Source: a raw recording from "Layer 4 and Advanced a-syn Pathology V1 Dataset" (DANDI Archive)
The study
Alpha-synuclein preformed fibrils, which seed Lewy-like aggregates, were injected into mouse primary visual cortex (V1). Neuronal calcium was then imaged in vivo, in layer 4 at 3-6 months after injection and in another mouse line at 11-13 months.

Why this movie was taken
It is one of many recordings made to follow V1 activity after injection. It shows live Scnn1a-Cre:GCaMP8s mouse 1086 at 4 months, in a spontaneous activity run; no stimulus is listed. The file does not say whether this mouse received fibrils or was a control. Two-photon imaging of GCaMP8s, mainly in layer 4 excitatory neurons; it brightens when they fire and does not label aggregates. Left: fluorescence, fixed contrast. Right: same field, dF/F against each pixel's 30th percentile in the clip, 0% (black) to +83% (white); fine speckle is noise, embossed edges are tissue motion. Imaged at 10 Hz; raw frames 241-840 of 3000, four averaged per movie frame (0.4 s), 150 frames, 0-59.6 s from clip start. Averaging blurs fast events. Frames were rigidly aligned (shifts up to 3 px), resized and smoothed; bleaching was not corrected. Scale not recorded; the picture may be rotated or mirrored. The clip was not chosen for its content and may be uneventful.

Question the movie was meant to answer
Which cells, if any, change in calcium signal during this minute, when, and are changes isolated or shared across the field?

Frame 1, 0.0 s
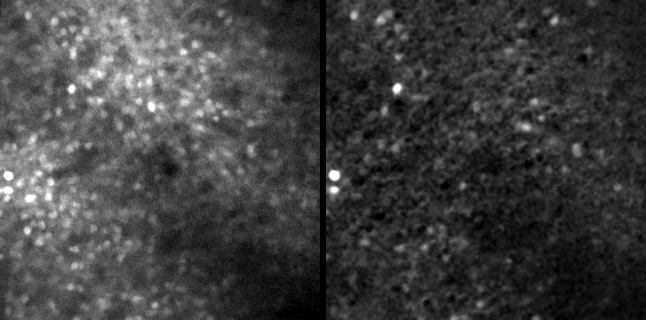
These are excitatory neurons of mouse primary visual cortex, mostly layer 4 cells carrying GCaMP8s. In the intact circuit they receive thalamic input and much denser recurrent input from one another, and they pass activity on to layer 2/3. Spikes open voltage-gated calcium channels, and the calcium that enters binds GCaMP, so a soma brightens within tens of milliseconds and fades over a fraction of a second or longer after a burst. With no stimulus listed, this run probes ongoing activity. In the wider study, alpha-synuclein aggregates might alter it, but this animal's treatment is unknown and aggregates are unlabelled.

At the start the population is mostly quiet, with a few neurons active independently. Two neighbouring somata at the edge of the densely labelled cluster, and one in the other labelled group, stand far above their own baselines, so they have probably just fired bursts. A scattering of others is weakly raised, while most cells sit near baseline. One of the brightest somata in the raw image shows almost no dF/F, so its brightness is sustained, perhaps from high expression or resting calcium. The dark patch mid-field is probably a blood vessel or its shadow, and the dim flank may reflect shading or weaker expression rather than silence.

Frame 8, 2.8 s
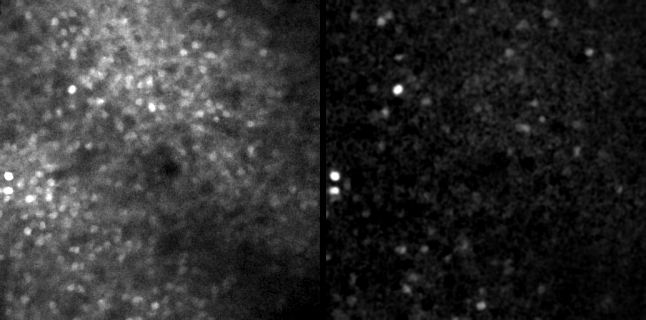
Three strongly active neurons, the neighbouring pair and the single cell in the other labelled group, stay far above baseline throughout these 2.8 s. GCaMP8s normally decays well within that time after a brief burst, so my earlier reading of a just-finished burst now looks too simple: these cells are probably firing repeatedly or holding raised calcium. The dF/F display saturates at their level, so spiking rhythm and whether the pair fluctuates together cannot be read.

Around them, weaker activity turns over cell by cell. One soma on the sparse side of the upper group rises within the first second and stays modestly raised, another near the far lower edge climbs by about 2 s, and a few that began raised fade.

A diffuse lift of about 10% peaks at 2.0 s and is mostly gone by 2.8 s. It shows most in the densely labelled upper group but raises every part of the field in similar proportion, and the same cells stay in focus, so a shift in depth is not needed to explain it. Shared activity in dendrites and axons of the neuropil is the likelier source; in layer 2/3 of V1, neuropil signals are coherent over at least 200 µm [PMC5519560]. A fluctuation in recording brightness remains possible. Few somata rise clearly with it, so there is no population-wide burst.

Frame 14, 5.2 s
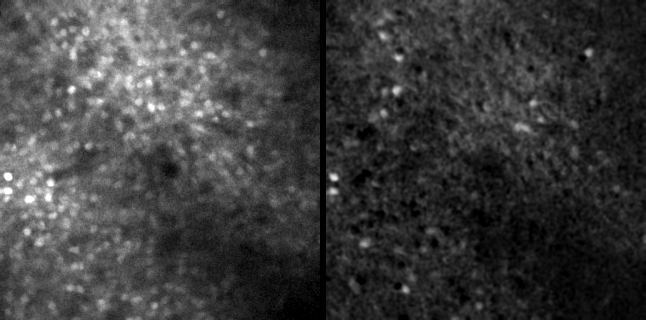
The single upper-group neuron is winding down after sustained firing, whereas the neighbouring pair is still strongly active. The single cell stays near saturation until about 4.0 s, then falls over roughly a second to a level that is lower but still high. A decline that slow suggests firing tapers off as calcium is cleared, rather than one burst simply decaying. The pair holds saturation to 4.4 s and slips only modestly by 4.8 s. Its sharper dip at 5.2 s comes with tissue motion, which gives many somata paired bright and dark edges, so it cannot be taken as a fall in firing.

A small knot of adjoining somata on the far side of the upper group strengthens from 3.2 s, peaks near 3.6-4.0 s and weakens by 4.8 s, so these neighbours may briefly share local input. The weakly active cell at the far lower edge fades.

The diffuse signal rises to 3.6 s, drops by about 15% everywhere to 4.8 s, then returns abruptly at 5.2 s. Both labelled groups and the dim flank fall in the same proportion while the same cells stay in focus, which favours a shared neuropil signal, or a change in recording brightness, over a focus shift. At 5.2 s brief motion adds to the change.

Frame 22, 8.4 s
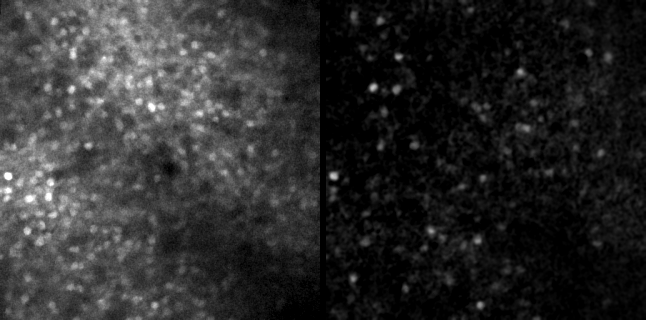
The circuit is still producing asynchronous, cell-specific activity. The neighbouring pair at the cluster edge is strongly active again at 5.6 s, with one member back at saturation. The two then diverge. From about 7.2 s the member nearer the upper group stays high while its partner falls to a weak signal, so closeness does not lock their firing together.

On the flank of the upper group, neurons burst in turn. One soma, already raised, peaks at saturation by 6.8 s. A second is modest at 6.8 s, saturates by 7.2 s and is weaker at 8.4 s, as expected for a burst of spikes followed by calcium clearance. The single cell that dominated this group earlier sits between these bursts at a steady, moderate level and sinks by 8.4 s. Two cells on the lower side rise by 6.4 s and stay modestly raised, and another in the upper group joins by 8.0 s. These staggered onsets argue against one shared drive.

The knot of adjoining somata is active again at 5.6 s, strongest near 6.8 s, then gradually weakens. The field-wide darkening at 8.4 s leaves the same cells in focus, so it looks like a drop in shared diffuse signal or in brightness; small fades then are uncertain.

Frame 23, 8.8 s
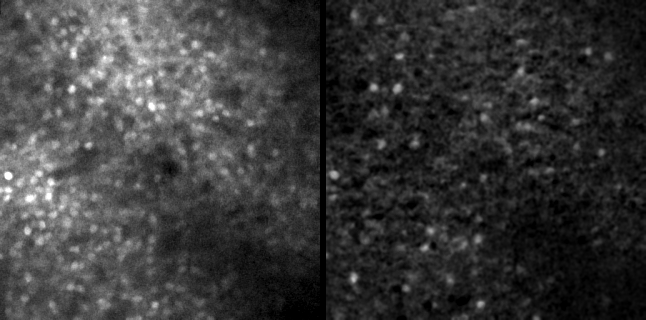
The same neurons stay active, and I see no convincing new burst or population event. Two somata on the flank of the upper group remain clearly raised: the one that fired near 7.2 s dims slightly while its neighbour, the single cell that dominated this group at the start, brightens, and two weaker cells below them persist. That suggests calcium left from recent spikes, with some continued firing in the older cell, rather than newly recruited cells.

The lift between somata is field-wide and arrives within 0.4 s. Streaks show that the tissue moved briefly, but the same cells stay in focus afterwards, so no lasting change of depth took place. Inactive somata gain less in proportion than the tissue around them and stand out as dark, cell-sized spots, which is what a neuropil signal rising between quiet cells would produce. Arousal or movement can raise V1 neuropil activity in other recordings; behaviour was not recorded here, so a shared neuropil signal with some motion is a reasonable guess.

The active member of the cluster-edge pair and several lower cells weaken or hold even as the background rises. They may be clearing calcium. One soma in the knot stands out more than its neighbours, but this is too uncertain to call firing.

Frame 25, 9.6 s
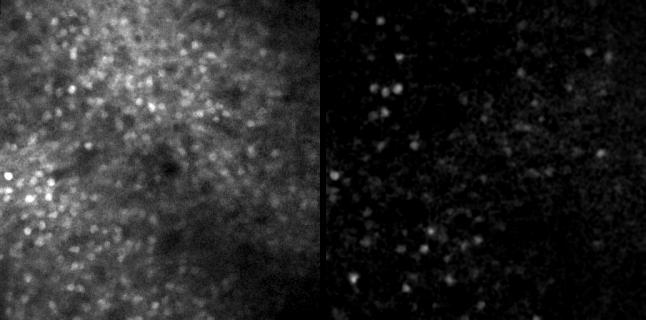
A small set of neighbouring neurons on the flank of the upper group is becoming active one cell at a time. A soma between the two already raised cells is near background at 8.8 s, clearly raised by 9.2 s and still raised at 9.6 s, and one just below it strengthens by 9.2 s. Both rise while the surrounding signal falls, so new spiking with calcium entry explains them better than the field-wide swing. Of their older neighbours, the cell dominant at the start holds its level and is probably still firing, while the one that burst near 7.2 s keeps fading. Shared local input or recurrent excitation could link these cells, but the staggered onsets do not show a common trigger.

Elsewhere, a soma at the far upper edge and one on the sparse side rise modestly, so recruitment is not confined to this patch.

The diffuse lift collapses by 9.6 s, by about 10% over both labelled groups and the dim flank alike, and the dark, cell-sized spots go with it. That fits a shared neuropil signal subsiding between quiet cells, with tissue settling after the brief movement as a lesser part.

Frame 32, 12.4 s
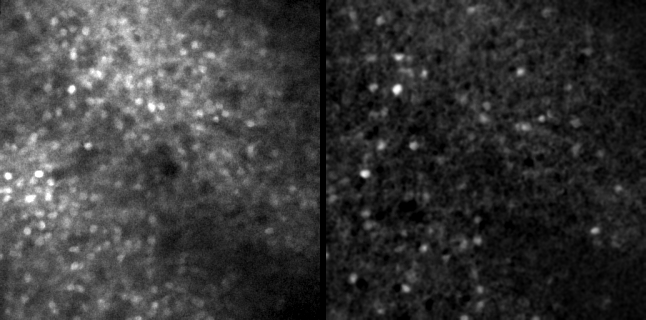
The flank neuron that dominated the upper group at the start fires hard again while its neighbours fall away, so the patch recruited by 9.6 s does not build into a shared burst. It never returned to baseline after its first bout. It now climbs through 10.4 s, saturates by 11.2 s and holds until at least 12.0 s, easing slightly at 12.4 s. A rise over about a second, then a plateau, suggests repeated spiking adding calcium faster than the cell clears it. The soma beside it, recruited at 9.2 s, is nearly lost by 11.2 s, and the one below fades more slowly.

Other neurons join separately. The isolated soma between the two labelled groups, weakly raised since 10 s, brightens clearly at 11.6 s. A cell in the dim flank rises by 11.6 s and stays raised, supporting shading or weak expression there rather than silence. A soma in the dense lower cluster appears at 12.0 s and is strongly active at 12.4 s, consistent with a new burst.

The lift at 10.4 s has streaked motion edges and is gone by 10.8 s; the later, gradual lift leaves the same cells in focus and may be shared neuropil activity.

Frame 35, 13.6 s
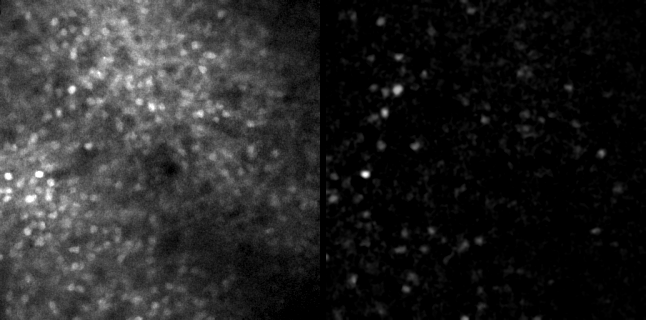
The lower-cluster neuron that became active at 12.4 s keeps firing, while the dominant flank neuron winds down. The cluster cell saturates by 12.8 s, holds through 13.2 s and eases only slightly by 13.6 s. This suggests continued spiking, although slow calcium clearance could prolong the signal. The flank neuron comes off saturation after 12.8 s and fades gradually, as expected if spiking slows while calcium is cleared.

The two somata close to that flank neuron that were recruited near 9.2 s become active again. The one immediately beside it rises at 12.8 s and weakens by 13.6 s, whereas the one just below strengthens at 13.2 s and barely fades. Their return as a neighbour declines could reflect shared local input, but does not show that one cell drives another. A distant cell on the sparse side also emerges, so activity remains scattered.

The diffuse signal collapses after motion edges at 12.8 s, by 10-16% in every region and with the same cells still in focus. Withdrawal of shared neuropil activity or a drop in brightness explains this better than a focus shift. Modest fades, including that of the dim-flank cell, are therefore uncertain, but the soma that rises to 13.2 s against this fall is convincing.

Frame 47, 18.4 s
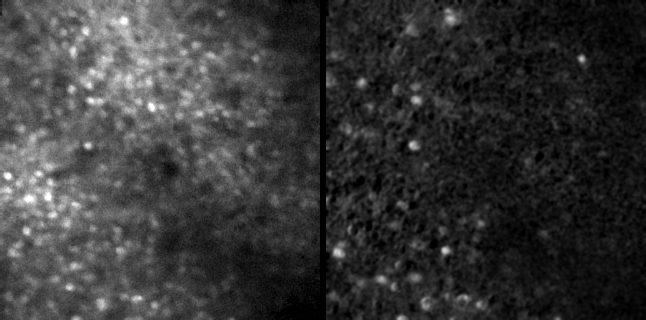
Firing stays scattered and cell-specific at first, then an abrupt change in the tissue plane obscures it. The cluster neuron active since 12.4 s holds near saturation to 16.4 s, suggesting sustained spiking. It then fades to almost nothing by 18.4 s; slower firing and calcium clearance may contribute, but the soma may also be leaving focus.

On the flank, the dominant cell keeps fading while its immediate neighbour strengthens by 16.0 s, and both are largely lost by 17.6 s. The isolated soma between the two labelled groups, already active at 11.6 s, strengthens again by 15.6-16.0 s and remains strong to 18.4 s. Motion doubles its profile at 16.0 s, but its persistence makes real activity plausible. A sparse-side soma, faint at 17.2 s and bright by 18.0 s, is a better candidate for new firing than most, though its rise falls within the plane change.

From 16.8 s, embossing spreads, the arrangement of even the inactive somata changes, ring-like profiles appear near the lower edge, and different somata dominate the raw image. This shows movement in depth, so the many "new" cells, including those at the upper edge, do not establish a population burst, and cells that vanish here have not necessarily gone quiet.

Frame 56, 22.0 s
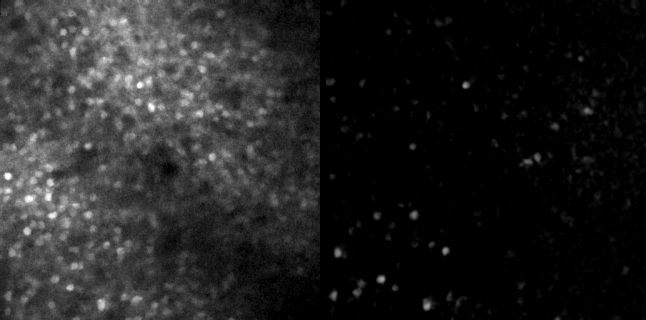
Individual neurons are again firing separately, now seen in a changed tissue plane. The clearest event is in the upper group: one soma near background at 19.2 s is strong by 19.6 s and saturated at 20.0 s, weakens, rises again almost to its peak at 21.2 s and fades to 22.0 s. Abrupt rises followed by slower declines, in a single cell, fit at least two clusters of spikes, each followed by calcium clearance.

Two adjoining somata on the sparse side, beyond the dark patch, rise together from 18.8 s and stay modestly raised, so they may share local input, though motion at onset limits that reading. A lower-cluster soma brightens at 19.6 s and remains raised. Several cells near the lower edge, first bright as the plane shifted, also stay bright as the background collapses. That suggests sustained calcium, but their appearance together may only mean they came into focus. One had a ring profile at 18.4 s, as expected when GCaMP fills the cytoplasm but not the nucleus, and now looks solid, so the plane has probably shifted within it.

The isolated and sparse-side somata fade gradually, while the upper-edge cells largely vanish, supporting caution about the latter. The tissue has not returned to the view of the first 16 s. The final field-wide drop is too uniform to call neuronal silencing.

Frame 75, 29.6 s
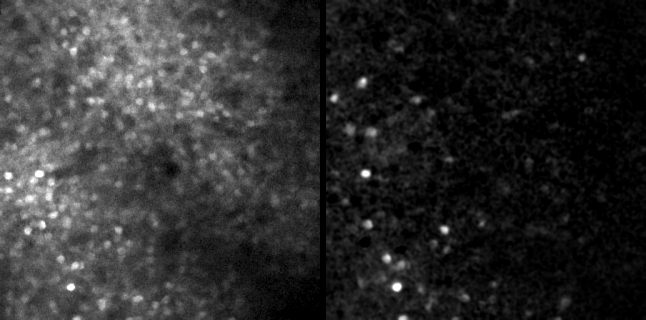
Firing passes from a few active neurons in a dim field to a near-coincident recruitment of about ten scattered cells. Two neighbouring somata on the side of the upper group toward the dense lower cluster brighten by 23.2 s and stay raised while most else falls, so real spiking, perhaps with shared local input, is likely. The darkness elsewhere to 25.6 s is too uniform to call silence.

At 26.8 s the diffuse signal jumps by 10-19% everywhere, and between then and 28.0 s about ten neurons rise, across both labelled groups, the lower side and the sparse side. The arrangement of inactive somata does not change, so these are probably real bursts rather than cells coming into focus, and the dark, cell-sized spots are probably quiet cells against brighter neuropil. A brief common input to a selected subset would explain the timing, and this many onsets in about a second exceeds what independently firing cells should give; most neurons still do not join.

The participants then go their own ways. The cluster-edge soma that fired at 12-16 s saturates and stays there through 29.6 s, and a soma near the lower edge persists, suggesting repeated spiking. A cell in the upper group fades by 28.4 s and one at the sparse side's upper end by 29.6 s, while several lower somata strengthen. So onset looks shared, but duration is cell-specific.

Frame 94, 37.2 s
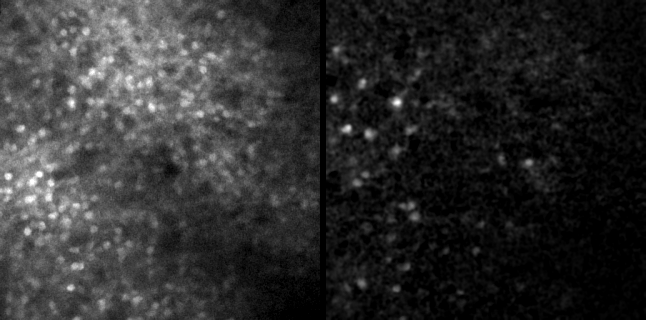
The active group of neurons is turning over cell by cell, with earlier cells going quiet as others take over. The cluster-edge soma stays bright to 31.2 s and is weak by 32.0 s. The lower-edge soma is saturated to 31.2 s and weak by about 33 s, while a neighbour on the cluster's sparse side saturates near 31 s and fades by 33.6 s. Although these cells began within about a second of one another, their different end times are cell-specific: each probably stops spiking and clears calcium on its own schedule.

One of two neighbouring somata between the upper group and the cluster climbs to near saturation by 31.2 s and holds to about 35.6 s, even as the background darkens at 34.4-34.8 s. Repeated spiking fits better than one burst; its partner stays only modestly raised. At the upper group's flank, a soma quiet at 34.8 s saturates by 35.6 s and is still strong at 37.2 s, a convincing new burst. At the same step one of the two neurons active since 23 s jumps back almost to saturation. A few adjoining lower-cluster cells rise weakly at 35.2-35.6 s, possibly through shared local input. The diffuse signal lifts at 35.6 s too, but the same cells stay in focus, so shared neuropil activity is a likelier companion than a plane shift.

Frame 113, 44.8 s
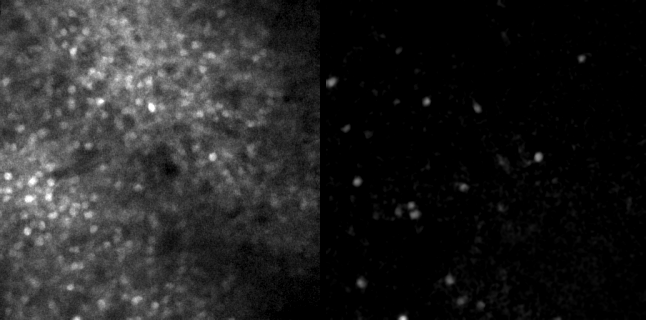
Neurons keep firing in small, changing sets. One of the two neighbouring somata between the upper group and the cluster, the one that held a plateau to 36 s, dips by 38.4 s, saturates by 39.6 s, stays very bright to 42.4 s and is weak by 44.8 s. Its partner only fades, so this looks like a second bout of repeated spiking followed by calcium clearance. The flank soma that burst by 35.6 s declines over several seconds, probably with some continued firing.

The adjoining lower-cluster cells stay raised as the background falls at 38.4 s, which favours real activity. At 38.8 s two of them jump together, one nearly to saturation and the other close behind. Brief motion at that step blurs the size of the jump, but both stay raised afterwards, so shared input or mutual excitation is plausible. They then part: the first subsides over about a second while the second climbs to saturation by 42.4-43.6 s, so any shared local input does not produce equal firing.

A soma beyond the dark patch is clear by 42.0 s and persists. By 44.8 s others, including one at the upper group's outer edge, stand out despite a dark background: dispersed recruitment, with no population burst.

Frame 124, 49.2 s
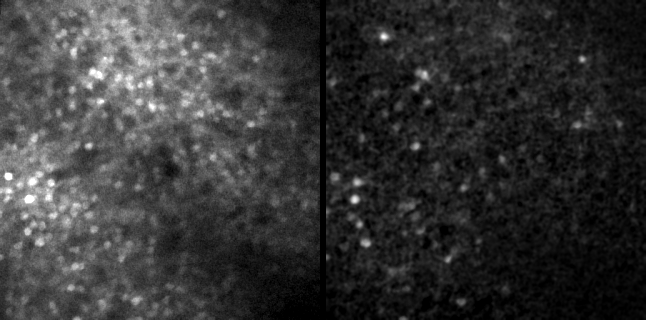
The active set turns over again, and one neuron in the dense lower cluster takes the lead. That soma is near baseline at 44.8 s, clear by 45.6 s, close to saturation from 46.0 to 48.4 s and eases slightly by 49.2 s, which suggests repeated spiking. It was already bright in raw fluorescence before it rose, so strong resting signal does not mean a cell is unresponsive. Its immediate neighbour stays only moderately raised, so the two are not firing equally.

The soma beyond the dark patch fades from 46.4 s, probably as spiking slows and calcium clears. In the upper group, one soma flashes at 47.2 s, weakens by 48.4 s and rises again at 49.2 s, while a cell between the two groups strengthens by 48.4 s, against a darkening background. These staggered courses favour separate firing.

At 48.8 s a soma near the upper edge brightens abruptly and is still climbing at 49.2 s, probably a new burst. The diffuse lift then, 10-17% in every region, leaves the same cells in focus, and its dark cell-sized spots are probably quiet somata against brighter neuropil, so weaker rises are uncertain.

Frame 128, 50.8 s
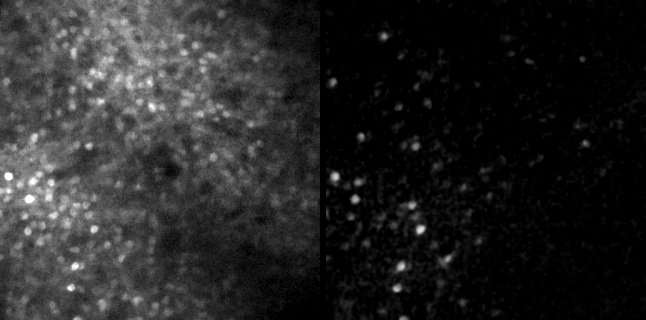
Firing shifts toward the dense lower cluster, where several neurons become active within about a second of each other. A soma on its sparse side is weak at 49.2 s, clear by 49.6-50.0 s and near saturation at 50.4 s. Two neurons further toward the lower edge follow, faint at 49.6 s and strong by 50.8 s; one of them was also active after 27 s. Another, bright in raw fluorescence at the cluster's outer edge, is a member of the pair that fired at the start of the clip, and it climbs again to 50.4 s. They rise as the background falls, so spiking with calcium entry is convincing. Shared local or recurrent input could explain their proximity in time, but the staggered onsets and many inactive neighbours argue against a cluster-wide burst.

The earlier leader in the cluster weakens from 50.4 s, as does the upper-edge soma after holding to 50.0 s, consistent with slower spiking and calcium clearance. A cell between the two groups peaks at 50.0 s, then declines, so the recruitment is not confined to the cluster. The diffuse signal persists slightly around the cluster; local neuropil activity could explain that.

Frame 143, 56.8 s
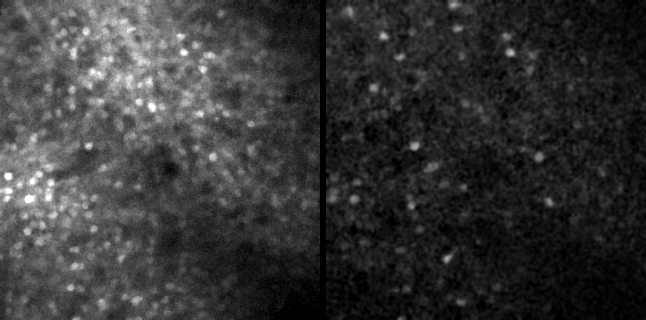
The brief concentration of activity in the dense lower cluster dissolves, and firing disperses again. The neurons recruited there by 50.8 s fade over several seconds and are largely lost by 56.0 s, mostly while the background is dark, as expected if spiking stops and calcium clears.

Two other neurons peak near 52.0 s. The soma between the two groups rises from modest to saturated, then declines slowly but remains clear at 56.8 s, so some spiking probably continues. The cluster soma that led at 46-50 s, bright in raw fluorescence, also saturates in a second bout but drops faster. Their shared peak could be coincidence or common input, as most neighbours do not join.

In the upper group, one soma jumps at 51.2-51.6 s, sinks to a modest level and recovers by 56.8 s, and the upper-edge soma that fired near 49-50 s brightens again at 55.6 s. Two somata beyond the dark patch and one near the lower edge also stand out, probably from new spiking. The field-wide lift builds from 55.6 s by 9-15% in every region. Shared neuropil activity fits such an even rise better than a plane shift would, with dark cell-sized spots where somata stay quiet, but weaker rises are uncertain.

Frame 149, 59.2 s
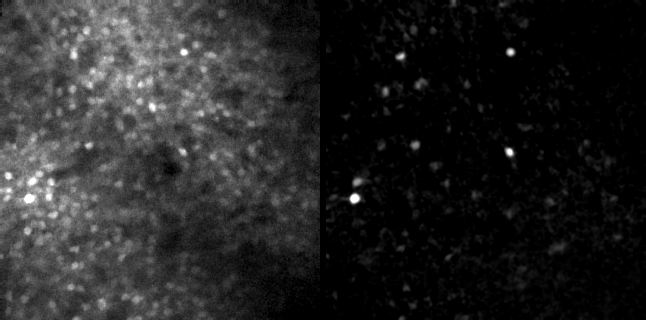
Four neurons burst on their own schedules as the clip nears its end, so firing stays sparse and cell-specific. An upper-group soma, already raised at 56.8 s, saturates by 57.2 s and eases only slightly by 59.2 s, probably through repeated spiking. Two widely separated somata, one beside the dark patch and one at the upper group's outer side that was also active in the first 9 s, jump by 58.4 s. The first stays strong, while the second weakens by 59.2 s. The lower-cluster soma that fired at 46-50 s and again near 52 s, bright in raw fluorescence, climbs from modest to saturated between 58.4 and 59.2 s for a third bout, and its neighbour rises only moderately.

The diffuse signal collapses after motion streaks at 58.0 s, and the view of the tissue also changes somewhat from about 57 s. A plane shift could therefore contribute to the paired jump, but persistence against the dark background favours spiking. The somata beyond the dark patch fade beforehand; the cell between the groups stays modestly raised.

Over the minute, small sets of neurons overlap, most clearly in the near-coincident onsets of about ten cells at 27 s, which suggests occasional common input, but I see no population burst. With treatment unknown, this pattern cannot be attributed to alpha-synuclein.

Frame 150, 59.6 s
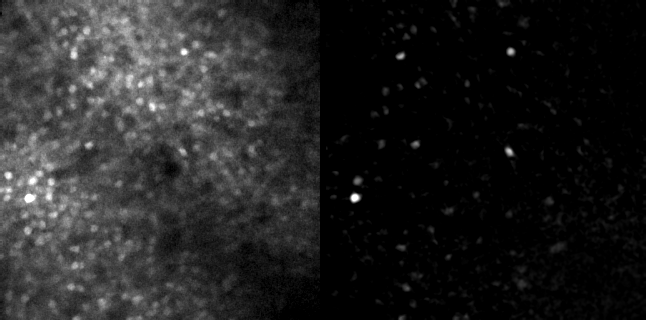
The same few neurons stay active through this last step, and no cell is convincingly recruited. The lower-cluster soma remains saturated, so it is probably still spiking or has not yet begun to clear its calcium; the display ceiling hides which. The upper-group burster and the soma beside the dark patch have both come off their peaks but remain strong, and the lower-cluster neuron's moderately raised neighbour dims too, as does the cell between the groups. Slower spiking with calcium clearance would explain this, although weak signals fall across the field at the same time, so a small brightness or focus shift may contribute. The cell at the upper group's outer side changes less.

The bright cluster soma holding its level while its neighbour fades again shows that adjoining neurons need not follow the same course. The clip ends with sparse, separately timed activity and no population burst.

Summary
Excitatory V1 neurons, mainly in layer 4, combine thalamic and recurrent input. When they spike, calcium enters and GCaMP8s brightens, then fades as calcium is cleared. Over this minute firing stayed sparse and the active set kept changing, though several strong cells came back. Three neurons were strongly active at the start, two of them adjacent at the cluster edge; that pair diverged from about 7 s. The third, on the upper group's flank, eased by 5 s but stayed raised while neighbours joined in turn (6.8-9.6 s), and held a second plateau near 11-13 s. A lower-cluster cell was active from 12.4 to 16.4 s. At about 16.8 s the tissue moved in depth and did not return to its first view, so cells that vanish or appear around 17-19 s are not evidence of firing changes. A clear single-cell event followed at 19.6 s, with a second rise at 21.2 s. At 26.8-28.0 s about ten scattered cells, including that lower-cluster cell, became active almost together, then ended separately. A cell between the two groups held plateaus at 31-36 s and 39.6-42.4 s. Several neurons, mainly in the lower cluster, overlapped at 49.6-50.8 s, then dispersed. Separate bursts closed the clip (57-59.6 s).

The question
The movie answers this largely. Individual neurons clearly change at separate times: the upper-group cell at 19.6 s, still fading at 22.0 s; the flank soma at 35.6 s; the lower-cluster soma at 45.6-50 s, near 52 s and at 59 s. Most changes are isolated, but not all. The onsets at 27 s are more crowded than independent firing should give, and the inactive tissue did not change there, so a brief common input to a subset is likely; the 49.6-50.8 s overlap is borderline. Most neurons joined neither, so there was no population burst. The whole field also brightens and dims together, often by 10-20% within a second. These swings have similar proportions in bright and dim regions, add about as much signal to quiet somata as to the tissue around them, and usually leave the same cells in focus. That favours a shared diffuse signal, probably neuropil, over focus shifts; brightness changes and brief motion, as at 5.2 s, may add to it. Because the view changed at 16.8 s, weak sustained signals before then are uncertain. Averaging and display saturation hide spike timing, and nothing here links activity to alpha-synuclein.

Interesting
1. Some neurons hold strong signals for seconds, such as the cell between the groups at 31-36 s. This could mean sustained spiking or slow calcium clearance. The plateau is clear; its cause is not. Unsaturated 10 Hz traces would show its shape, and targeted patch recording would separate the two.

2. The 27 s recruitment begins with a field-wide lift at 26.8 s, and its members are scattered rather than adjoining. A common input reaching neuropil and a selected subset of somata is one explanation, and chance overlap with a brightness swing another. My confidence is moderate for the shared onset and low for its cause. Counting such events over all 3000 frames, with neuropil subtraction, time-shuffled controls and a record of running and pupil size, would test it.

3. A few strong cells recur: the flank cell (0-4 and 11-13 s), the cluster-edge cell (12-16 and 27-31 s) and a lower-cluster soma, bright in raw fluorescence even when its dF/F is low, with three bouts from 45.6 s on. Judged by position they are the same neurons. High expression, raised resting calcium or a hyperexcitable state could each contribute. The recurrence is fairly secure, the cause uncertain. Repeated sessions, calibrated or lifetime calcium imaging, and post hoc matching to phospho-alpha-synuclein staining would help.

